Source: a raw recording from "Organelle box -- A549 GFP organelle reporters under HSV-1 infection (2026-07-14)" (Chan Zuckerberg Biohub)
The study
Live A549 human lung adenocarcinoma cells, each well carrying one GFP-tagged organelle marker, are left uninfected or given mCherry-tagged herpes simplex virus 1 (HSV-1) at MOI 3, and imaged on a spinning-disk confocal every 3 h.

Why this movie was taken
It is one of many fields collected to follow organelle reporters with and without infection; nobody chose it for what it shows, so it may be uneventful. This well received virus; uninfected wells A1 and B1 are the controls. Top left: GFP-tagged NCLN, an endoplasmic reticulum marker (maximum projection, which may not span the cells' whole depth). Top right: label-free phase, one plane. Bottom left: the virus's mCherry, which fills infected cells, one plane. Bottom right: Hoechst (DNA), one plane. Seven frames, at 0, 3, 6, 9, 12, 15 and 18 h after virus was added; 0.351 µm per pixel. Cells can move, divide or detach unseen between frames. Fluorescence is reduced in size, shown at gamma 0.7 with fixed contrast, and the brightest parts can saturate; bleaching, drift and focus are uncorrected.

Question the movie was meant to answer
Do the ER marker, cell shape, nuclear DNA stain and viral mCherry signal change over 18 h after virus is added, and if so when and in which cells?

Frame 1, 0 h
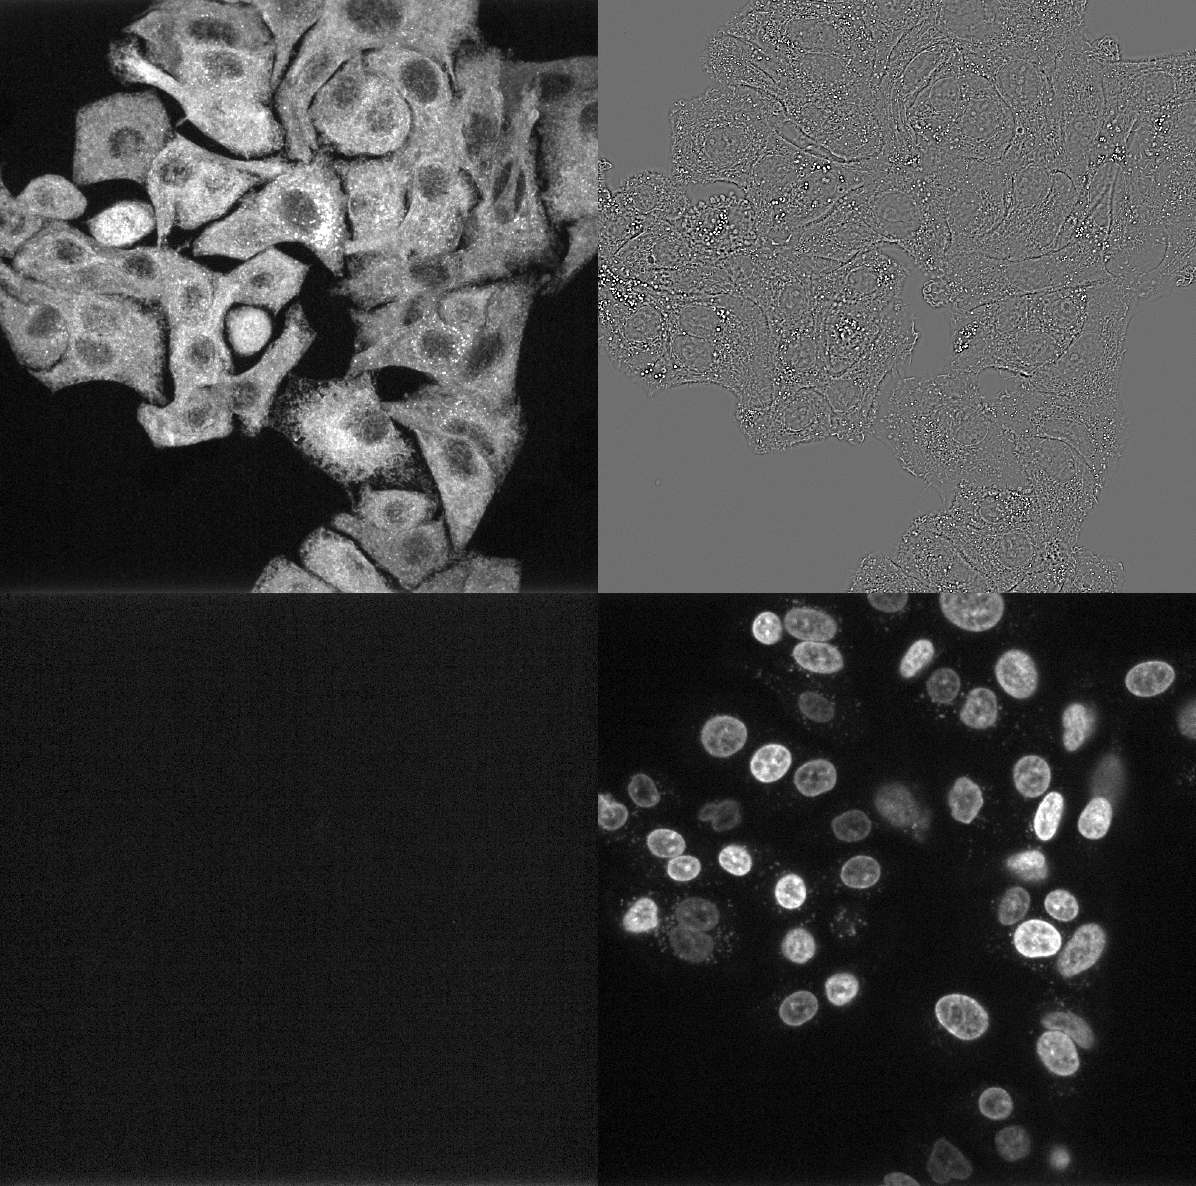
These A549 lung epithelial cells are uninfected by any visible measure, so this frame is the baseline. They lie flat in a cohesive island with free edges. NCLN (nicalin) is an ER membrane protein that, in other work, belongs to a ribosome-associated complex for making multi-spanning membrane proteins (PMC7505659). Its GFP signal fills the cytoplasm and leaves nuclei darker, as expected for ER. In one broad cell at the island's edge, the ER thins from a dense perinuclear mass to a lacy margin. Brightness varies between cells, and some carry perinuclear puncta, possibly lysosomal or aggregated reporter, that precede any viral effect.

Most nuclei are smooth ovals with textured chromatin and darker areas that are probably nucleoli. Two compact, NCLN-bright cells are rounded already. One blebs around a dim, folded nucleus; the other shows only Hoechst specks, so its nucleus is missing from this plane or already damaged. Neither has mitotic chromosomes, and their blebbing and rounding cannot be put down to viral gene expression.

HSV-1 is known to deliver its genome into the nucleus, where transcription and replication displace host chromatin, while the ER makes viral glycoproteins. The mCherry channel is at background, as expected before viral expression; it cannot show which cells virions have reached. At MOI 3, random uptake would leave about 5% of cells without an infectious particle, so timing differences between cells will be informative.

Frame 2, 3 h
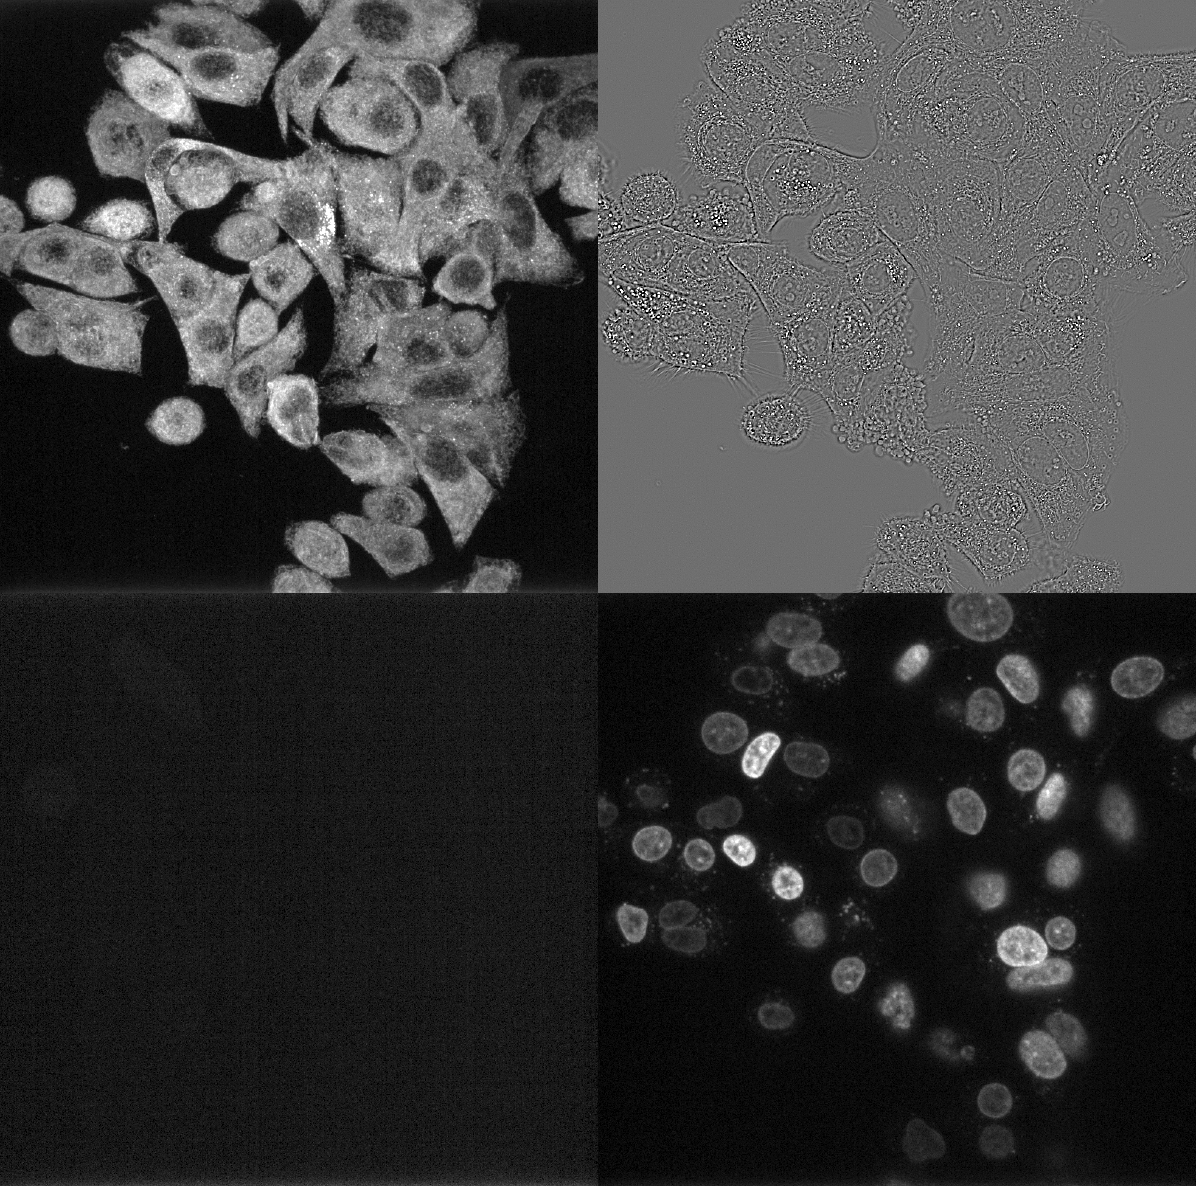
Many cells at the island's looser edges are pulling in and losing contact with neighbours, while those in the dense interior mostly stay spread. The NCLN-covered area falls from about 66% to 58% of the field, whereas in three uninfected fields it grows over the same 3 h, so this contraction goes with the virus-treated well. One rounded cell below the island remains tethered by radial retraction fibres, so it has contracted faster than its adhesions have released; nearby, another compact cell blebs, which suggests strong cortical contraction. NCLN still marks cytoplasmic ER, now packed into smaller, thicker cells, so its brightness need not mean more protein. In one narrowed cell, NCLN puncta have clustered beside the nucleus.

Two contracted cells at the upper left show mCherry barely above background, possibly the first viral expression; equally NCLN-bright rounded cells lack it, which argues against simple bleed-through. The more elongated one has a dim, rim-stained nucleus, as do some mCherry-negative cells. This could be early chromatin displacement, but a nucleus lifted out of the single plane would also dim.

The contraction is early: in HeLa cells, visible HSV-1 cytopathic change was reported from 8 to 10 h (PMC6249643). Virus entry, undetected early expression or something in the inoculum could all drive it.

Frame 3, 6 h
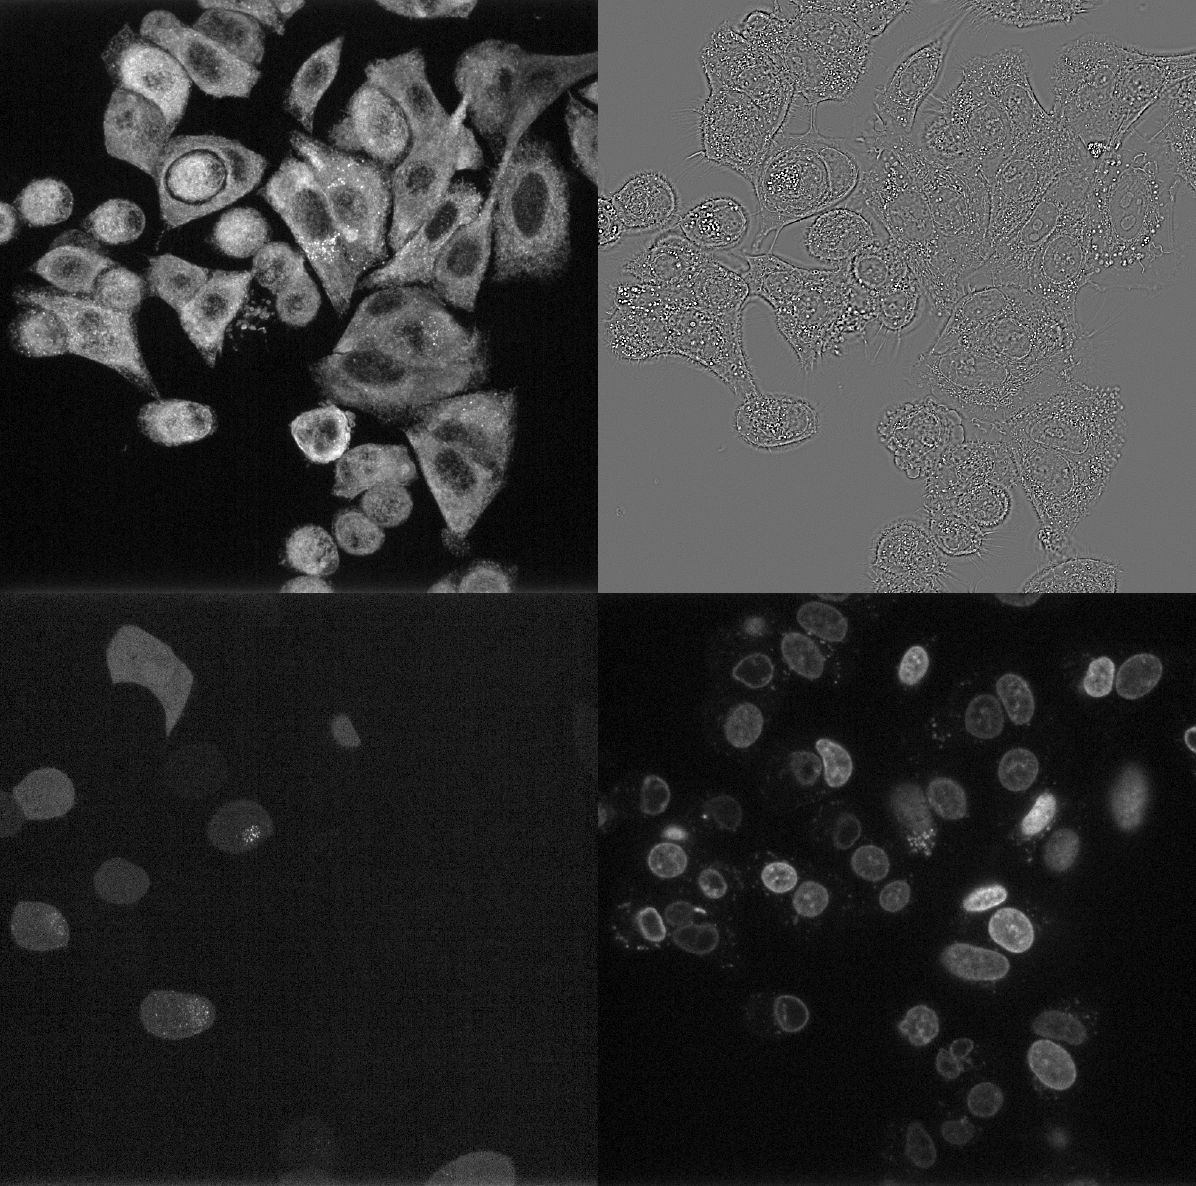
Viral gene expression is now unmistakable but uneven. mCherry fills roughly ten cells, with a few more barely positive, mostly compact or rounded ones on the loose side of the island, including both 3 h candidates and the tethered cell. Several have Hoechst reduced to a sharp rim around a dark interior. That pairing strengthens the case for chromatin pushed outward, probably by viral replication compartments, over a simple focus effect. mCherry puncta in a few rounded cells could be virion assemblies or degradative vesicles.

NCLN persists in positive cells, so ER loss is not evident; compaction still confounds its brightness. In the narrowed cell, the puncta beside the nucleus also carry Hoechst, which favours lysosomes or autofluorescent bodies over ER. Spread cells mostly remain mCherry-negative, although gaps are opening between them. A blebbing, NCLN-bright cell is also negative, so contraction does not require detectable mCherry. A compact cell that lacked an in-plane nucleus at 3 h is gone, and a cluster of NCLN-positive fragments lies where it sat: it has probably broken up without ever showing mCherry.

In the upper left, a cell partly wrapped by its neighbour at 3 h now sits in a vacuole, the host's nucleus bent into a crescent: a cell-in-cell structure, possibly entosis. The inner cell is faintly mCherry-positive, its host not detectably so.

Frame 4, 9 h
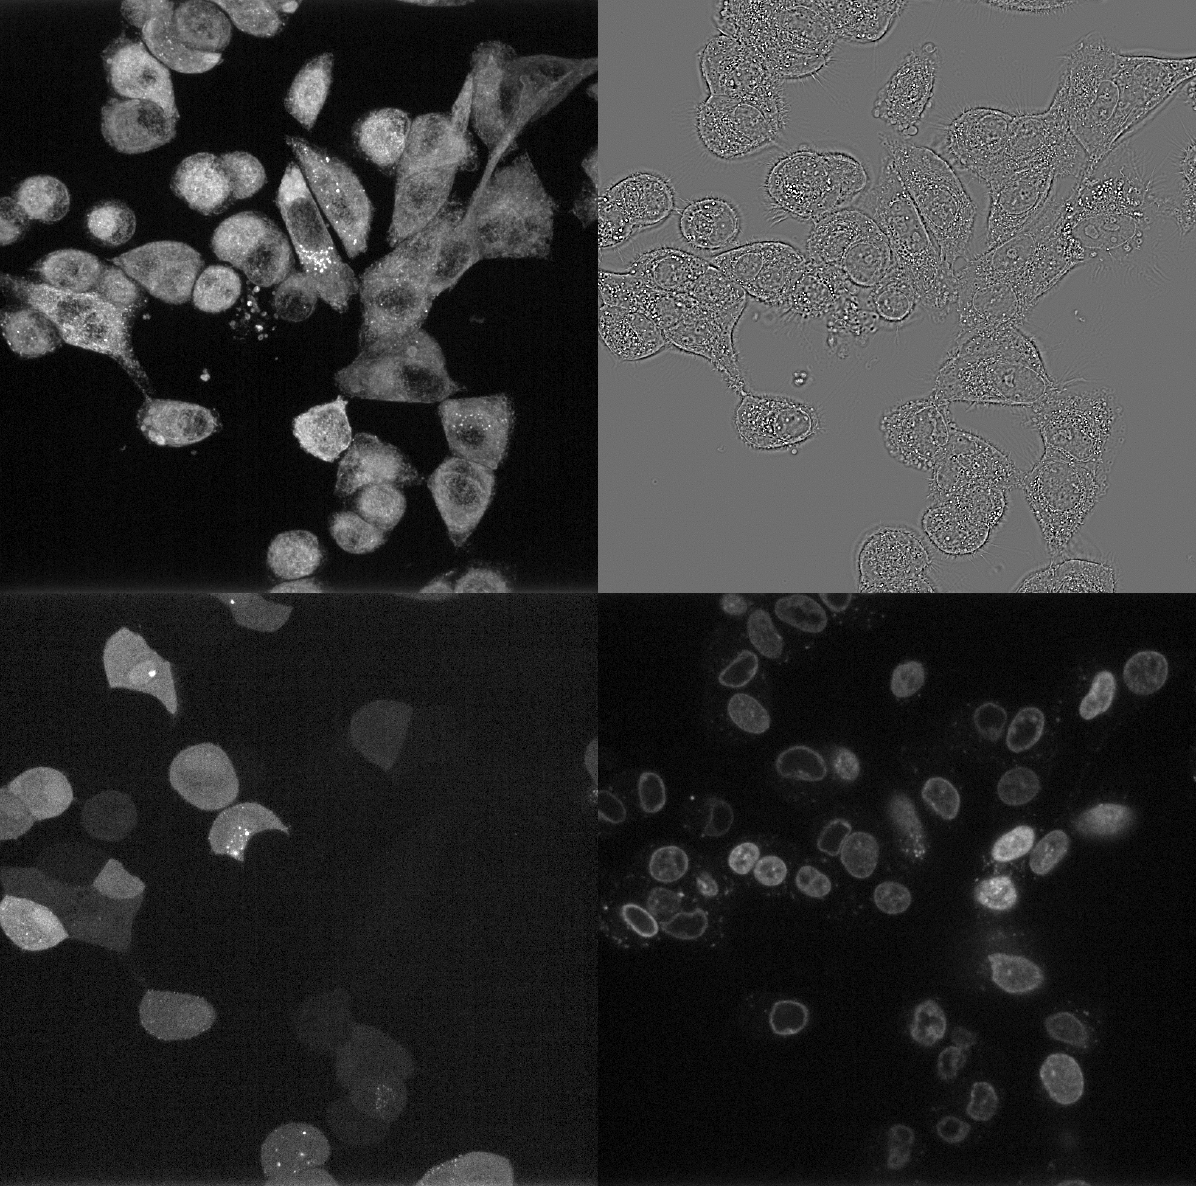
Viral gene expression is spreading through the population and rising within cells: mCherry-positive cells roughly double to about twenty, and most earlier positives brighten. New, dimmer positives include the compact lower cluster, suggesting later onset or slower progression rather than, necessarily, a second round of infection; onset in other HSV-1 cultures varied by more than 3 h between cells (PMC5671993). The NCLN-bright cell that blebbed while negative is now faintly positive, so its contraction may have preceded detectable expression. In a rounded cell at the island's upper edge, mCherry and a Hoechst rim appear together, which fits chromatin being displaced as infection advances; a small positive body that lay against it at 6 h is no longer separate.

The cell-in-cell vacuole has gone. A strongly mCherry-positive cell with a large, rimmed nucleus and coarse granules like the inner cell's, probably that cell, now sits beside one with a filled nucleus and mCherry barely above background. This suggests release rather than digestion, with the former host perhaps just starting to express. Nearby, another positive cell wraps around a negative neighbour.

NCLN persists, though the tethered cell now shows ER folds around its nucleus and bright peripheral lumps, possibly ER remodelling. Several mCherry-negative island cells also narrow and separate. Cells in uninfected wells keep spreading over this interval, so infection below detection or signals from infected neighbours explain this better than handling stress.

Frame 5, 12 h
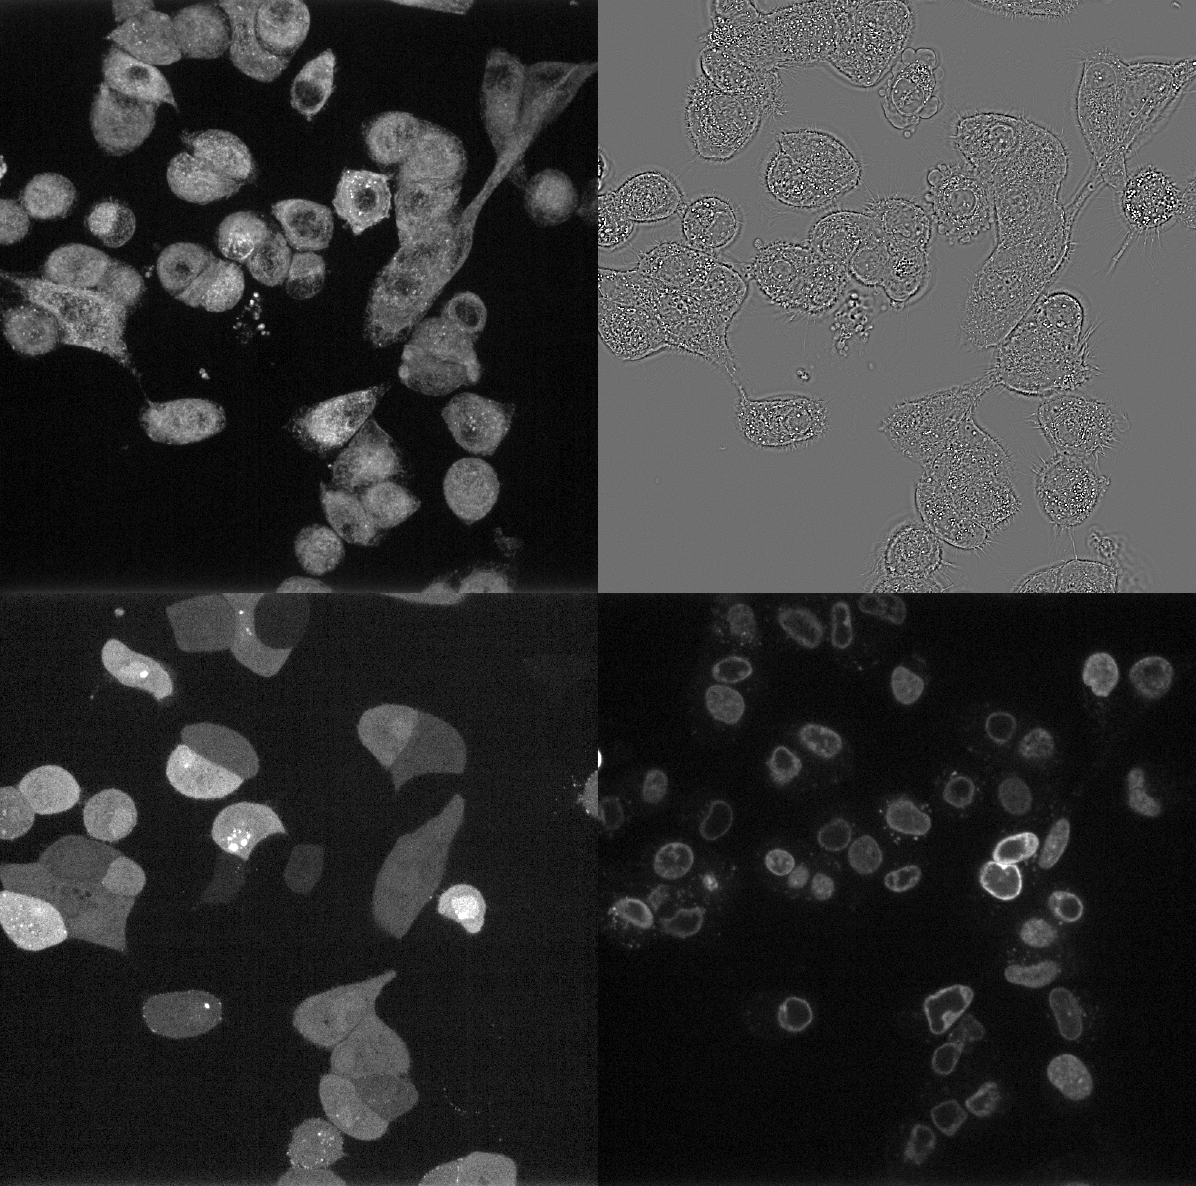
Infection has now reached the island's interior, with mCherry-positive cells rising from about twenty to roughly thirty. The clearest case is the elongated central unit: two nuclei that were bright and filled at 9 h, when mCherry there was barely above background, are now intense Hoechst rims around dark interiors, and mCherry is clear. Their rims stay bright and sharp, so chromatin displacement explains this better than focus loss; a third nucleus alongside, outside the positive area, stays filled. Several new positives adjoin early ones, which fits either spread of progeny virus or slow primary infection. The probable former host of the cell-in-cell pair is one: it now clearly expresses mCherry, at about a third of its partner's level, with chromatin still textured. One small, intensely positive cell beside the island has no obvious 9 h precursor and may have moved in.

Rounding still does not track mCherry. Several negative island cells contract, one leaving long retraction fibres and another keeping a filled nucleus, while the lower cell that blebbed earlier re-spreads into a taper as its mCherry rises.

NCLN persists. The tethered cell's ER folds and lumps have largely gone, weakening the case for lasting ER remodelling. Its diffuse mCherry has stopped rising rather than fallen, while one bright spot and scattered peripheral puncta could be virions or vesicles.

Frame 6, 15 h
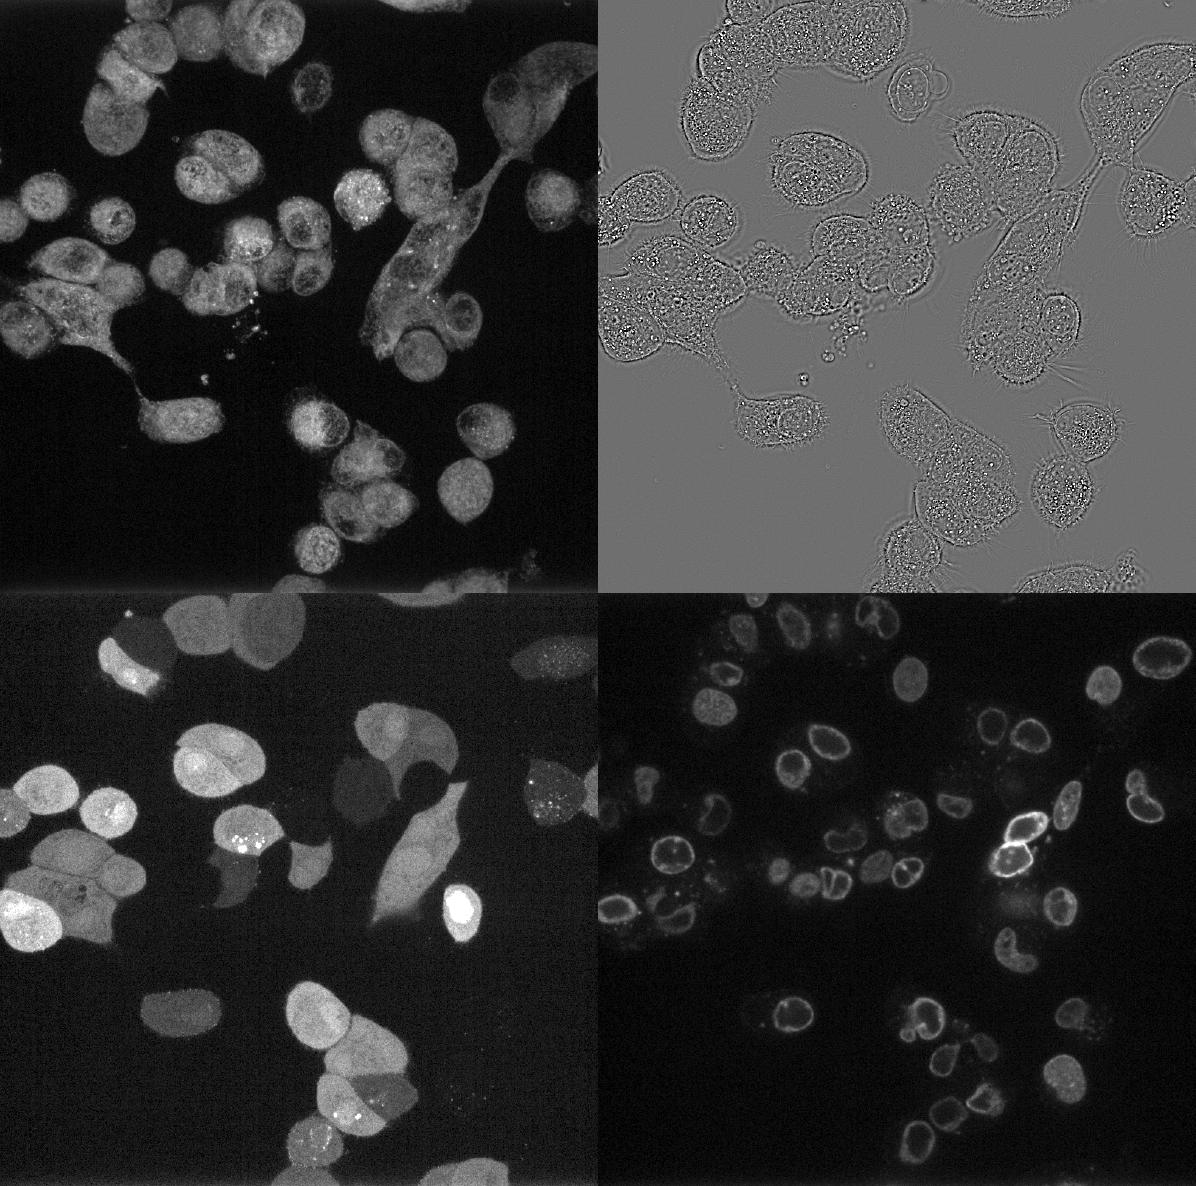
Infection is now mostly deepening within cells, with a few new ones joining. The paired rounded cells at upper left, probably the former cell-in-cell partners, show it best: the dimmer partner, likely the old host, rises from about a third to over four-fifths of the other's mCherry while its textured nucleus hollows into a Hoechst rim. It is therefore running a few hours behind, by transfer from its neighbour or by its own late infection. mCherry becomes brighter over nuclei in this pair, the elongated central unit and the small intense cell, where it saturates. The viral reporter is probably accumulating in these remodelled nuclei, through either its own targeting or viral protein interactions.

Late positives include two cells at the right edge with dim mCherry and puncta; both had filled nuclei at 12 h and now show rims. Puncta alongside weak expression could be incoming or captured virus, or vesicles; at 12 h, similar dots lay outside a positive neighbour of the lower cell.

The lower cell's re-spreading proved temporary: it rounds again, brightens, and its nucleus folds. A blebbing, mCherry-negative cell near the top loses NCLN signal and granular phase texture but keeps a filled nucleus, suggesting injury without detectable viral expression.

NCLN otherwise persists, with new puncta in the central unit hinting at ER or reporter reorganization. The tethered cell's mCherry stays dim and its puncta fade, so virion assembly there remains unproven.

